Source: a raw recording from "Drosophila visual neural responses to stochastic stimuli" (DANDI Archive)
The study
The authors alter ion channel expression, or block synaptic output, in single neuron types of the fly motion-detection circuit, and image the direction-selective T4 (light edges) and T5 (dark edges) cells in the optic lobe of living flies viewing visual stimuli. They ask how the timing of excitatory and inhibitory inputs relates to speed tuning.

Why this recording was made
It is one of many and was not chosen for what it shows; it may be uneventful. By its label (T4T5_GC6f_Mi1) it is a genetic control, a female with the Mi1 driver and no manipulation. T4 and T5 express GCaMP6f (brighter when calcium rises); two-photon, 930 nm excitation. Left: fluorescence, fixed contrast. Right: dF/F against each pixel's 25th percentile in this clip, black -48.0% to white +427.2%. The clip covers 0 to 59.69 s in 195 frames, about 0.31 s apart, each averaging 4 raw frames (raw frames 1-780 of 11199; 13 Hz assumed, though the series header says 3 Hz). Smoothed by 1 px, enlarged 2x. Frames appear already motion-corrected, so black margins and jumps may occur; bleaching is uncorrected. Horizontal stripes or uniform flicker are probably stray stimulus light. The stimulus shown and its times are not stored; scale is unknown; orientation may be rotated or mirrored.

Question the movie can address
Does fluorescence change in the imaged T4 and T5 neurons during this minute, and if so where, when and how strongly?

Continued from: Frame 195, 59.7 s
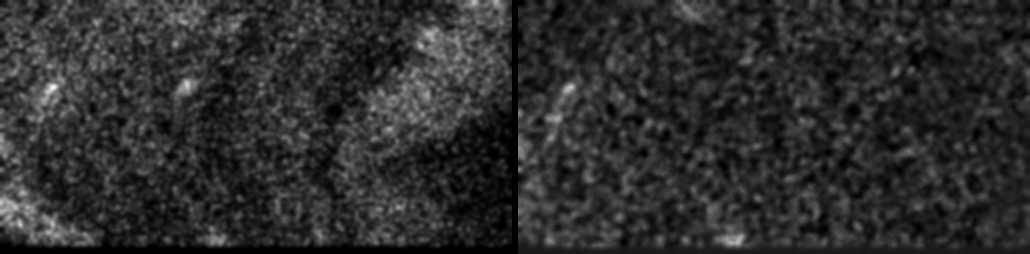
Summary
T4 and T5 turn image motion into directional signals: differently timed excitation and inhibition depolarize their dendrites, and their axons carry the result to four lobula plate layers. GCaMP6f reports the resulting calcium. In this unmanipulated Mi1-driver control, the oblique fibres settle from a slightly raised start, then the population rests until about 8.9 s and produces four bursts. The first builds from a forked process and the corner neuropil at 9.5 to 9.8 s to many sites at 12.3 s, moves away from the lower margin and ends by 15.7 s. The second starts weakly near 22 s, moves away from that margin after 24.9 s, peaks at 25.8 s and is gone by about 28.6 s. The third and strongest peaks at 32.6 to 32.9 s, moves toward the margin, and leaves a small, strong focus at 36.9 s. The fourth, from 44.6 s, also moves toward the margin until 46.2 s, with local rises to 49.8 s. Weak rises return from about 57 s. Stray light in the cell-free space suggests that the screen brightens from 8.5 s, dims from about 21 s, brightens from about 32.5 s, dims from 44.5 s and brightens again from about 57 s. The cells are thus mostly active while the scene changes and quiet under steady light or dark.

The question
The movie answers this well for place and time, and roughly for strength. Fluorescence clearly changes: compact processes in the dim strands rise at 12.0 to 14.5 s, 24.0 to 27.4 s, 32.3 to 34.2 s, 36.3 to 37.5 s and 44.6 to 46.2 s, many by several hundred percent dF/F, and two clusters exceed the roughly +427% display limit at 32.6 s. The corner neuropil nearly triples at 12.3 s and more than doubles at 33.2 s, but rises at most by half in the second burst and hardly at all in the fourth. The dense band shows no transient beyond stray light and is probably cell bodies. Strength is uncertain because of clipping, stray light in the reference level and small movements of a pixel or two, although no focus change was evident. Cell type, layer, direction preference and speed tuning cannot be read directly, and controls alone cannot show what Mi1 contributes.

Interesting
1. Active sites move away from the lower margin in bursts one and two, but toward it in bursts three and four. With the stray light, this would suit a light then a dark edge sweeping one way, followed by the same pair sweeping back across retinotopic columns. Confidence is moderate to high for the order, moderate for the cause. Aligning the full recording to stimulus times and mapping receptive fields would test it.

2. Bursts one and three, during brightening, recruit similar sites and the corner neuropil; bursts two and four, during dimming, share other sites. In two other control flies the stray light follows the same course, and a bright neuropil band likewise rises far more in the brightening phases. This could be T4 dendrites in medulla layer 10, with T5 carrying more of the dimming bursts. Confidence is moderate. Separate T4 and T5 drivers or layer markers would settle it.

3. Neighbouring strands often become active together at similar positions, as at 25.8 and 36.6 s, and some sites recover late, such as the edge cluster at 13.8 to 14.5 s. The strands may be parallel lobula plate maps, and late recovery may reflect lingering input or slow calcium clearance. Confidence is low to moderate. Directional edges with layer markers, and voltage imaging, would separate these.

